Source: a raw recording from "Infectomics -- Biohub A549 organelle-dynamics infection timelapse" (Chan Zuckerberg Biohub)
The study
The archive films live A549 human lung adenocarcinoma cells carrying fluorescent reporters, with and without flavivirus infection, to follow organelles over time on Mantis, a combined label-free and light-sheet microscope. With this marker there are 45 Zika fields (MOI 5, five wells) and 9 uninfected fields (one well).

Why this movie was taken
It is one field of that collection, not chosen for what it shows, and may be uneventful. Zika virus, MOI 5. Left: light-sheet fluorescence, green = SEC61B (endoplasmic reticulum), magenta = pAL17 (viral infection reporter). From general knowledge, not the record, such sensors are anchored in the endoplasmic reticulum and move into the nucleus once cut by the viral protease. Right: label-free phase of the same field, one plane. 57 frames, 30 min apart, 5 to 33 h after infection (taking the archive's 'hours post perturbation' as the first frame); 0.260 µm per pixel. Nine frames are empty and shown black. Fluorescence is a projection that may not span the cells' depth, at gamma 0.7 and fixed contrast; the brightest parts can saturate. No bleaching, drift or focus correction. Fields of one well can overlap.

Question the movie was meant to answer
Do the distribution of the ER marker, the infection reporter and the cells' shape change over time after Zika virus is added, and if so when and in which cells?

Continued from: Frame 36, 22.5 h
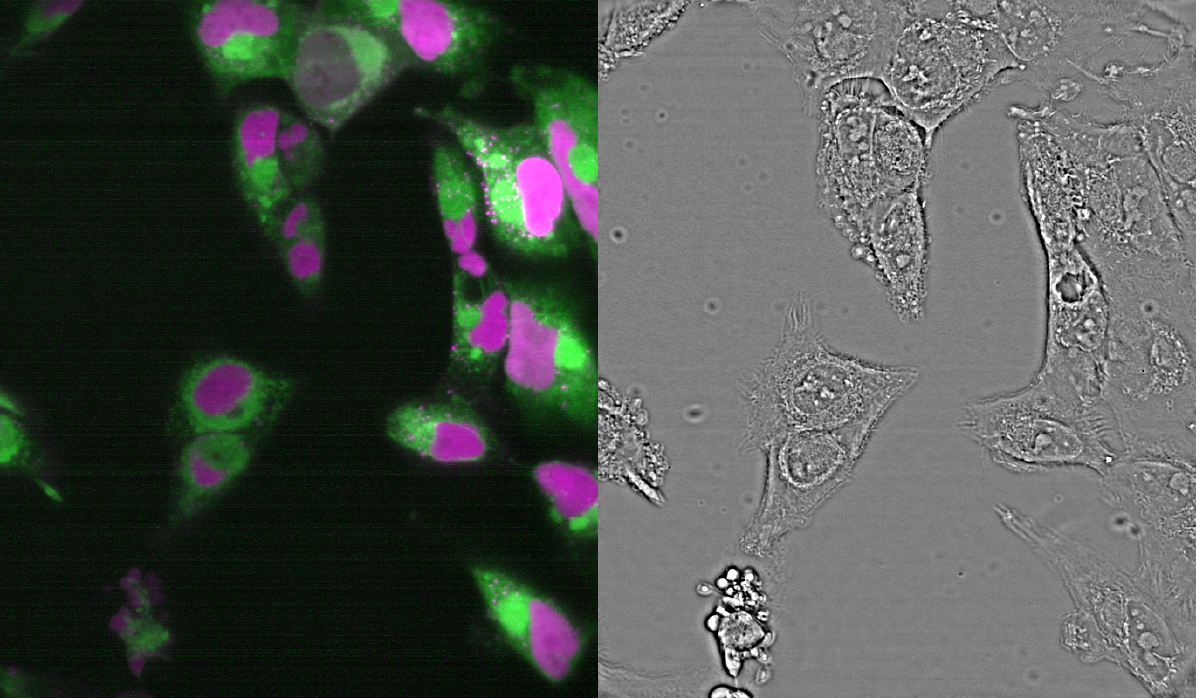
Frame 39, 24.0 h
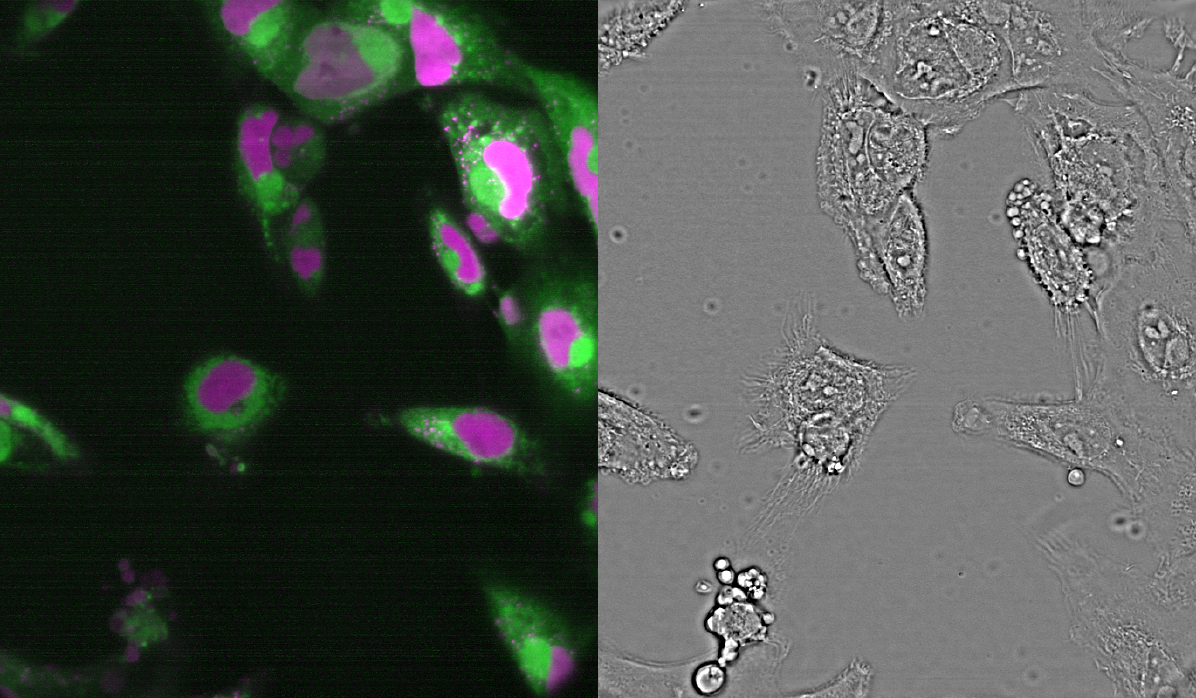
Two cells collapse in this interval, and both had a SEC61B mass against a deformed nucleus. The cell beneath the star-shaped one still looks intact at 23 h. By 23.5 h it has shrunk to a rounded body on retraction fibres, losing most of both markers, and by 24 h only bright fragments remain, so its recovery at 22.5 h was temporary. In the right-hand pair, the upper daughter probably dies between 23.5 and 24 h, leaving blebbed debris and a dim pAL17 body; the survivor, apparently the lower daughter, contracts with its nucleus curved around its SEC61B mass. Infection is a plausible trigger, but many cells with similar masses survive.

The depleted upper nucleus partly refills: its pAL17 rises by about a third from 22.5 to 24 h and again exceeds the cytoplasm, so nuclear import has resumed or the envelope has been repaired. It becomes notched beside its SEC61B mass at the same time. The upper right nucleus deepens from a bean into a crescent around its mass, strengthening the idea of ER pressing on nuclei.

The large right-hand nucleus draws out a lobe at 23.5 h that appears separate by 24 h. The upper daughter's "pinched-off" body had rejoined its lobe cluster by 23.5 h, so it was probably still connected.

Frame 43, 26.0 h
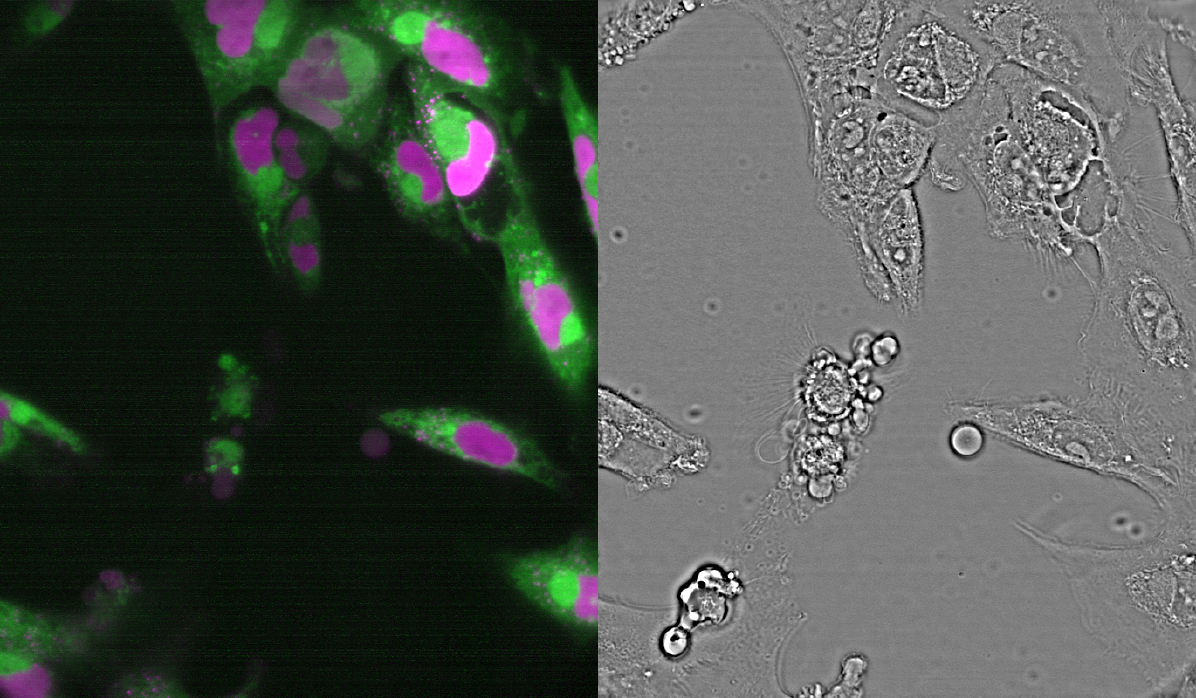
The star-shaped cell dies, and its death argues against a compact SEC61B mass being needed for collapse. It keeps its spread outline through 25.5 h, but it is already changing: from 24 to 25.5 h its nucleus loses about a third of its pAL17 and becomes notched beside a dark spot within the surrounding ring of ER. By 26 h it is a knot of blebs with SEC61B fragments and almost no nuclear pAL17, as if the soluble pool leaked out or was degraded. Rapid blebbing again resembles apoptosis, with infection a likely but unproven trigger.

The surviving right-hand daughter smooths by 25 h and spreads against its neighbour, its mass still in the hollow of its nucleus. That neighbour's mass grows beside its crescent nucleus while spaces crossed by SEC61B strands open below, suggesting continued ER remodelling, perhaps viral. The partly refilled upper nucleus extends a lobe around its own mass.

The large right-hand nucleus draws its "separate" lobe back by 26 h, so that was probably still tethered. The spindle cell left of it keeps a spread ER and oval nucleus, so cells differ widely.

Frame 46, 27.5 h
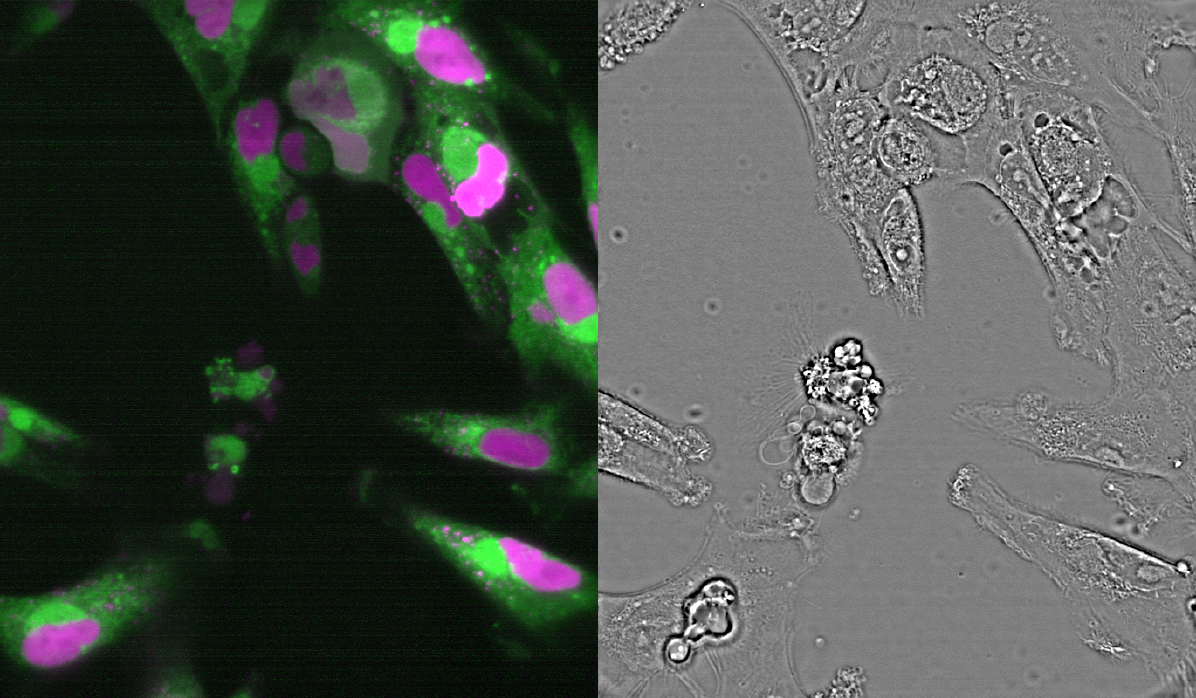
Infected-culture cells carrying a compact SEC61B mass can still polarise and migrate, so the mass does not quickly disable them. The lower right cell crawls inward from 26.5 h, with its mass between the nucleus and a long puncta-rich process. The surviving right-hand daughter extends a similar process by 27 h while its nucleus elongates. A mass on the front side of the nucleus would suit ER gathered around the centrosome as well as a viral compartment.

The large right-hand nucleus again carries a pAL17 body that looks separate at 27.5 h; because an earlier one rejoined, I cannot call it a micronucleus. Below the crescent nucleus, the open space becomes several rounded pockets in phase, perhaps vacuoles or gaps between apposed cells.

The pAL17-depleted nucleus broadens its lower lobe around its mass without dividing. The small cell beneath it rounds up, its nucleus still pAL17-positive. The star-shaped cell's remains condense, no new death is clear, and the spindle cell keeps its oval nucleus and dispersed ER.

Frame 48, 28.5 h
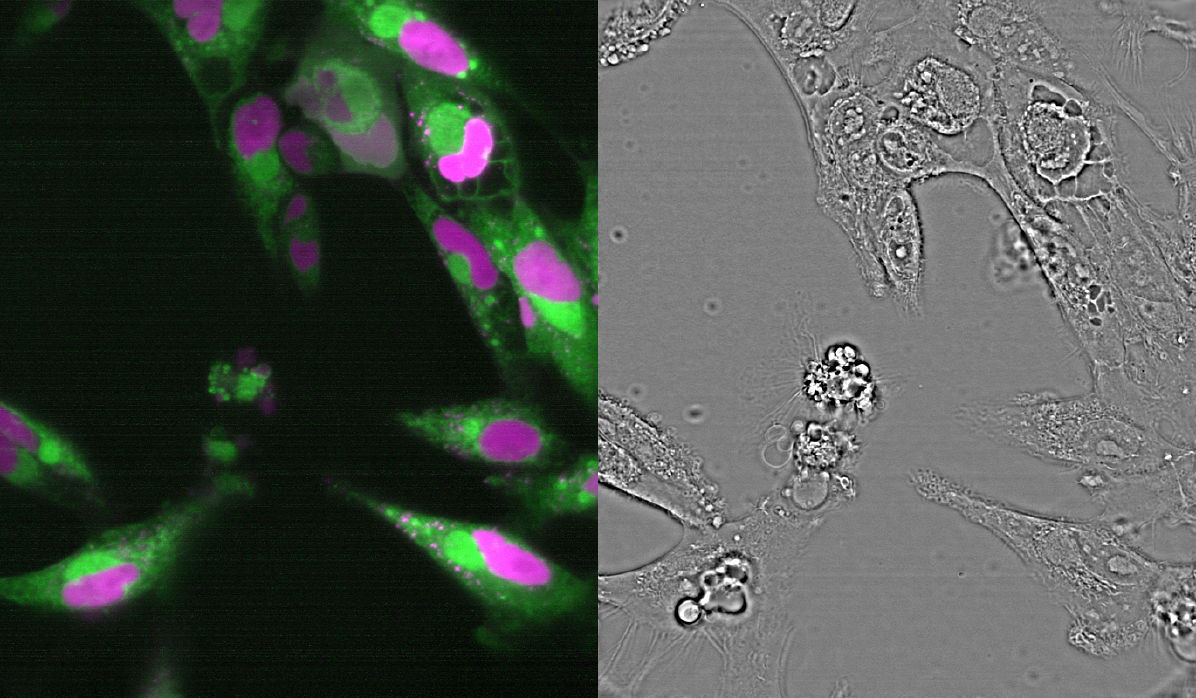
The crescent-nucleus cell at upper right now looks strained, with its cytoplasm opening around a core of nucleus and SEC61B mass. By 28.5 h, clear spaces below and beside the core are crossed by thin SEC61B strands that reach the cell margin. This favours intracellular vacuoles or stretched cytoplasm over my alternative of gaps between apposed cells, because the neighbouring daughter has moved away and the spaces remain. The star-shaped cell had perinuclear clefts before it died, but others closed theirs, so collapse is not assured.

Other cells with masses still crawl. The lower right cell lengthens its puncta-rich process with the mass still ahead of its nucleus, and the lower left cell extends toward the dead cell's remains, reaching them by 28.5 h. The remains' lower pAL17 body disappears then, perhaps through leakage; uptake is not shown.

The small cell beneath the depleted nucleus flattens without dividing, so its rounding was transient. The large right-hand nucleus keeps its separate-looking pAL17 body, now elongated.

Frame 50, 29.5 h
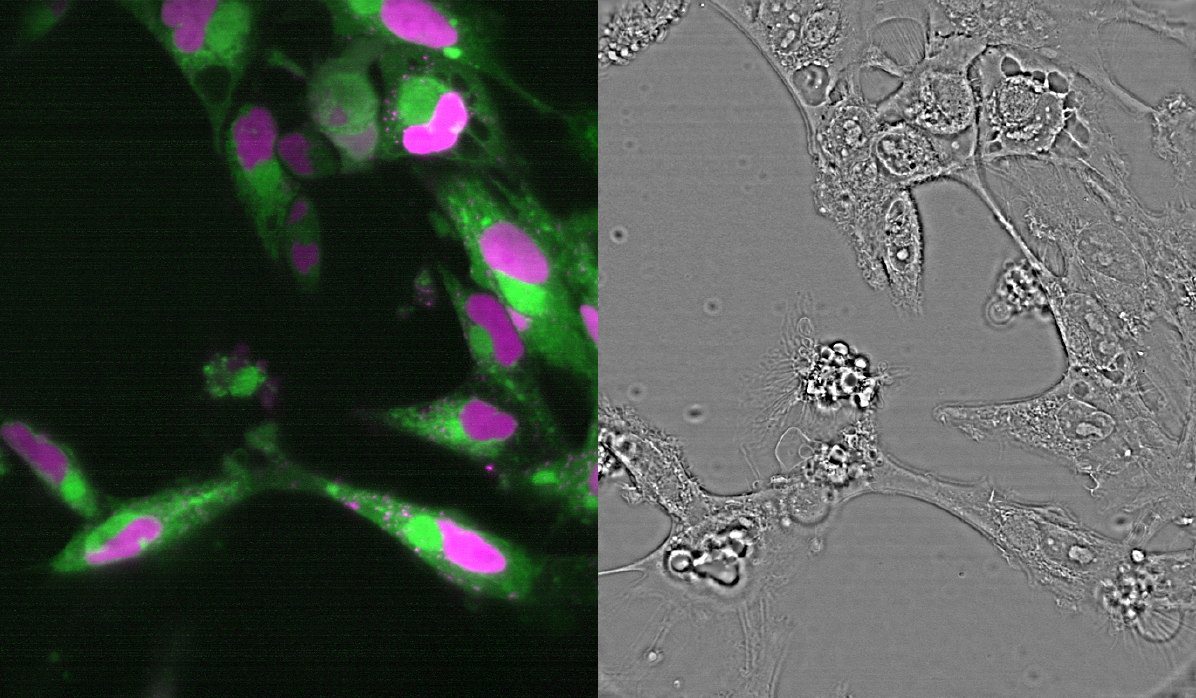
Two infected-culture cells, both carrying SEC61B masses, meet across the remains of the dead star-shaped cell. The lower right cell keeps extending its puncta-rich process, and by 29.5 h it touches the lower left cell's process, so the mass does not block directed protrusion. The lower left nucleus is drawn out and narrowed, probably by cytoskeletal tension.

The crescent-nucleus cell partly recovers: most of the open spaces below its core fill with SEC61B-positive cytoplasm, although some remain beside it. I called it strained at 28.5 h, but this vacuolation is again at least partly reversible, while the mass and crescent persist.

The spindle cell, until now my contrast, changes: its oval nucleus becomes notched by 29.5 h. SEC61B beside it is still granular rather than a compact body, so this could be early ER pressure or simply force from its shape change.

The pAL17-depleted nucleus shows less of its pale lobes as its cell contracts. The surviving daughter retracts its upper end, its mass unchanged.

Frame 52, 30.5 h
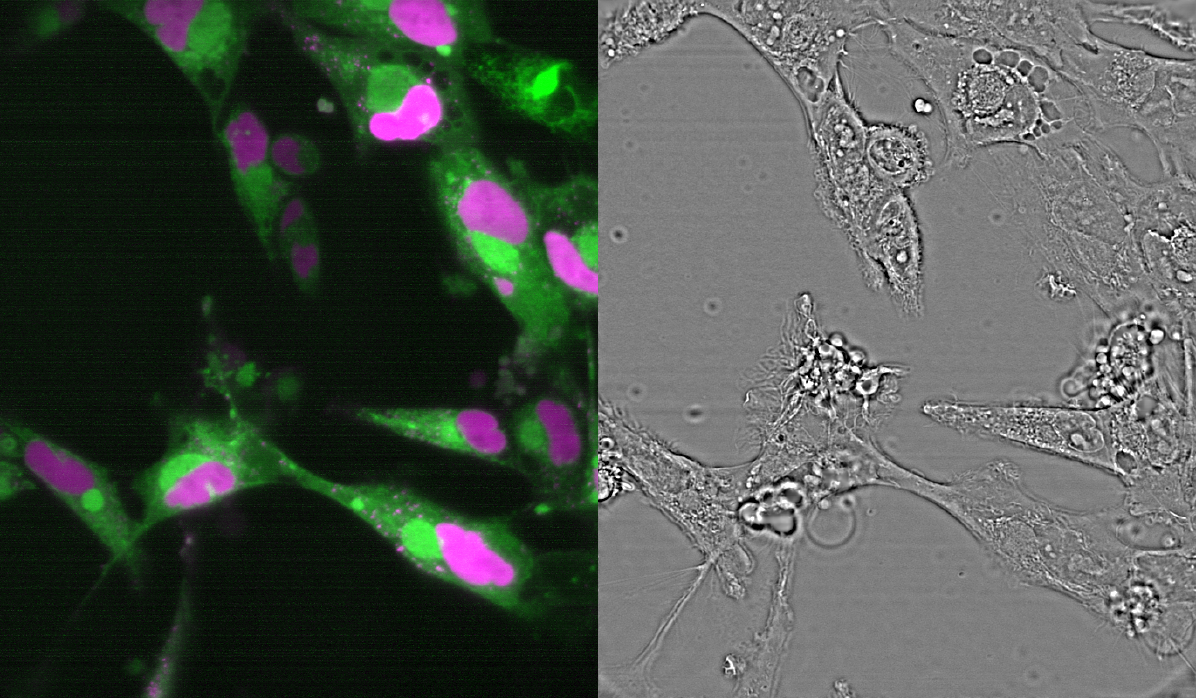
The pAL17-depleted cell in the upper group is lost between 29.5 and 30 h, apparently by dying. At 29.5 h it was tethered by a taut strand to the debris and surviving daughter on the right. By 30 h cell and strand are both gone, and blebbed fragments with the same unusual blend of markers lie beside that daughter. Its attachment probably failed and tension pulled the remains along the strand; the daughter shifts away at the same time. Its nucleus had emptied by 16 h but partly refilled by 24 h, so this was not one continuous decline: a temporary envelope rupture or import failure, then recovery and a later death, fits better, with infection a possible cause.

The lower left cell crawls onto the remains of the star-shaped cell, its rear retracting and its nucleus bending around the SEC61B mass. The crescent-nucleus cell spreads, though clear pockets persist along one edge.

A cell entering at upper right has a bright SEC61B body within reticular ER but no visible nuclear pAL17. Some uninfected cells also show SEC61B without visible pAL17, so it probably lacks the reporter and its infection state cannot be read. The large nucleus's separate pAL17 body has persisted since 27.5 h, making a micronucleus more plausible.

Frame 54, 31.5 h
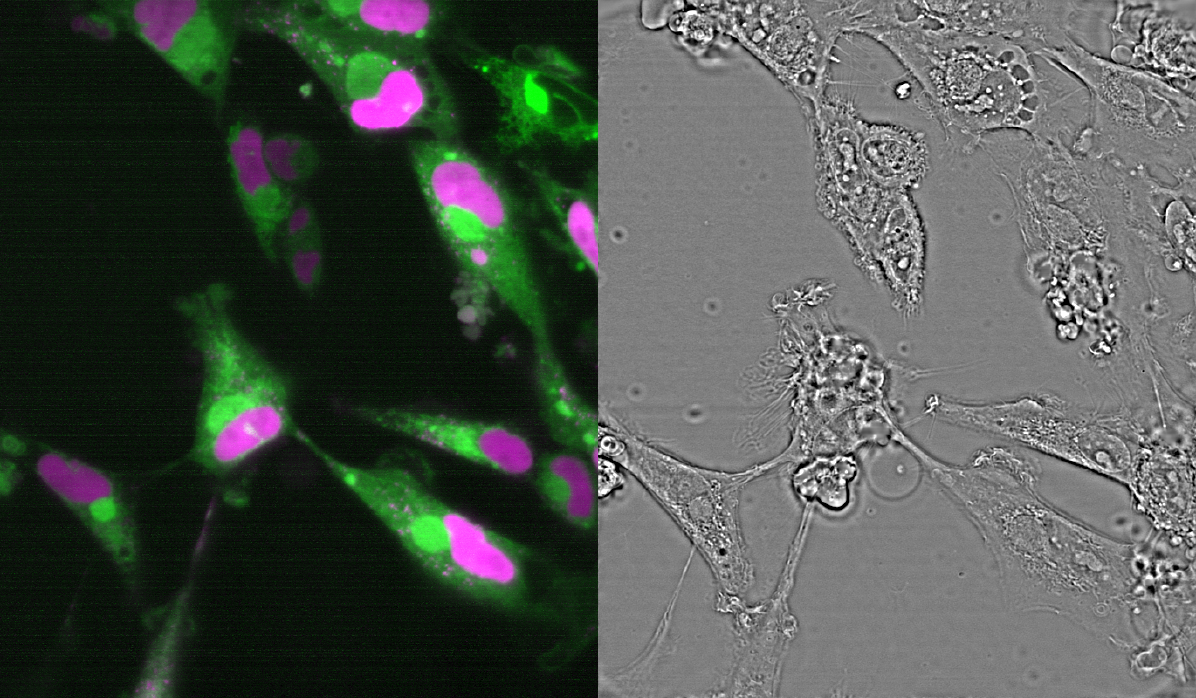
Another cell dies while crawling neighbours pull apart with their SEC61B masses intact. At the upper left edge, a cell still spread at 31 h is by 31.5 h a rounded, blebbed body with both markers broken into pieces; its cause cannot be read, but it adds to the scattered losses.

The lower left cell climbs fully onto the star-shaped cell's remains. Its body lengthens toward a frayed front, and its mass stays on the front side of the nucleus, as expected if the ER, viral or not, gathers near the centrosome. A SEC61B-positive streak persists across this nucleus, probably a fold of its envelope made by bending. The bridge to the lower right cell thins to a thread as that cell's process narrows.

The large right-hand cell elongates with its mass still in a nuclear hollow and its separate pAL17 body retained, which further supports a micronucleus. The depleted cell's debris shifts upward along this cell, probably attached to its surface; uptake is not shown.

The crescent-nucleus cell's edge pockets shrink, again showing reversibility. The upper right cell still shows no nuclear pAL17 despite its bright SEC61B body, so its infection state remains unknown.

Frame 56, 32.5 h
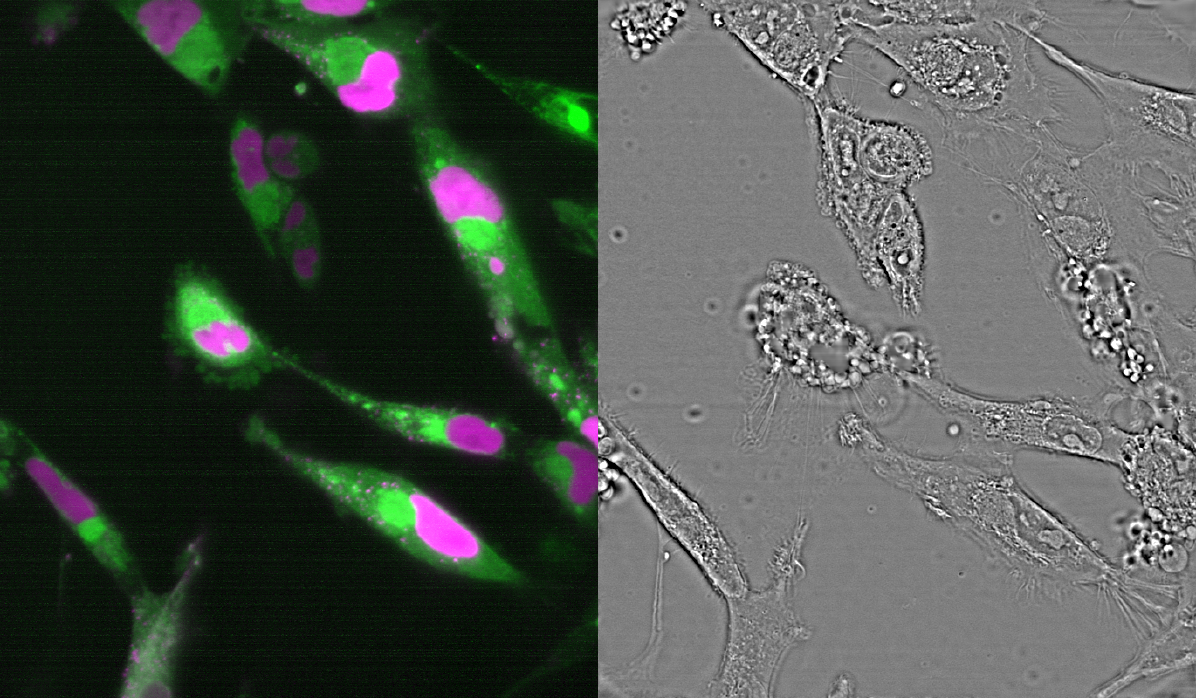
The cell that crawled onto the star-shaped cell's remains now contracts and blebs, probably the start of collapse. Its front withdraws by 32 h, and by 32.5 h it is compact and knobbly, leaving retraction fibres. Its smaller, cleft nucleus still holds most of its pAL17, with a haze around it that could be early leakage or cell thickness. Retained nuclear pAL17 argues against mitosis, but blebbing has reversed in other cells, so death is not yet shown.

Losing its links probably reflects this contraction: the lower right cell detaches by 32 h with its mass intact, while the spindle-shaped cell above it extends a process to the blebbing cell. A second cell at the lower left, with its own compact SEC61B mass ahead of the nucleus, narrows along with its nucleus.

The crescent-nucleus cell closes its edge pockets by 32 h, so that vacuolation was reversible while its mass persisted. The upper right cell becomes spindle-shaped, still without visible nuclear pAL17. The debris now shifts back down the large right-hand cell, which keeps its separate pAL17 body.

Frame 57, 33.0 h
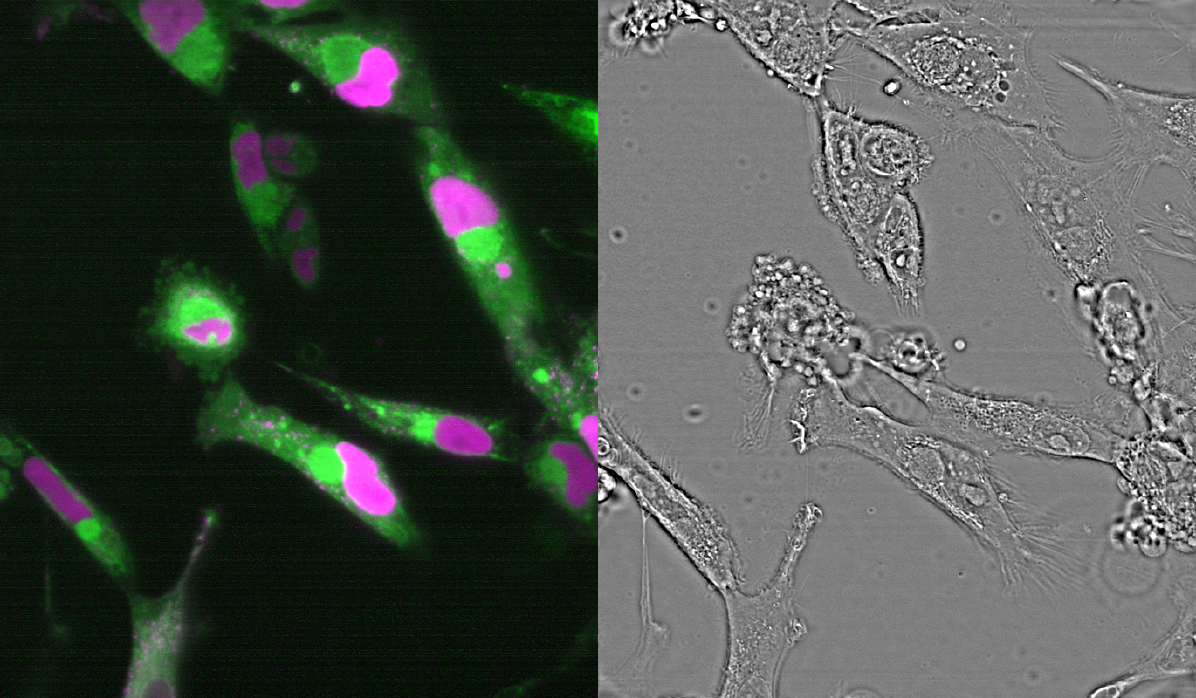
The blebbing cell moves further toward collapse: over 30 min its body rounds up and blebs cover its margin, while its cleft nucleus shrinks and loses some pAL17. SEC61B stays bright around that nucleus, so its membranes have not yet dispersed. The progression favours death over transient blebbing, probably apoptosis-like, but the movie ends before it fragments.

The lower right cell instead crawls toward it, its narrow tip broadening into a fan-shaped front. Its SEC61B mass leads the nucleus, which is now more indented around it, so this deformation is compatible with active migration. The spindle-shaped cell's process thins and draws back from the blebbing cell. The large right-hand cell keeps its separate pAL17 body, still a probable micronucleus.

Over the movie, nuclear pAL17 overtakes the cytoplasm between about 7 and 13 h, SEC61B masses with deformed nuclei become clear from about 16 h, and deaths are scattered from 18.5 h. Uninfected fields from the same experiment keep dim nuclei and a spread ER to 33 h, so cleavage and ER condensation here very probably report Zika infection. The cause of each death remains unproven.

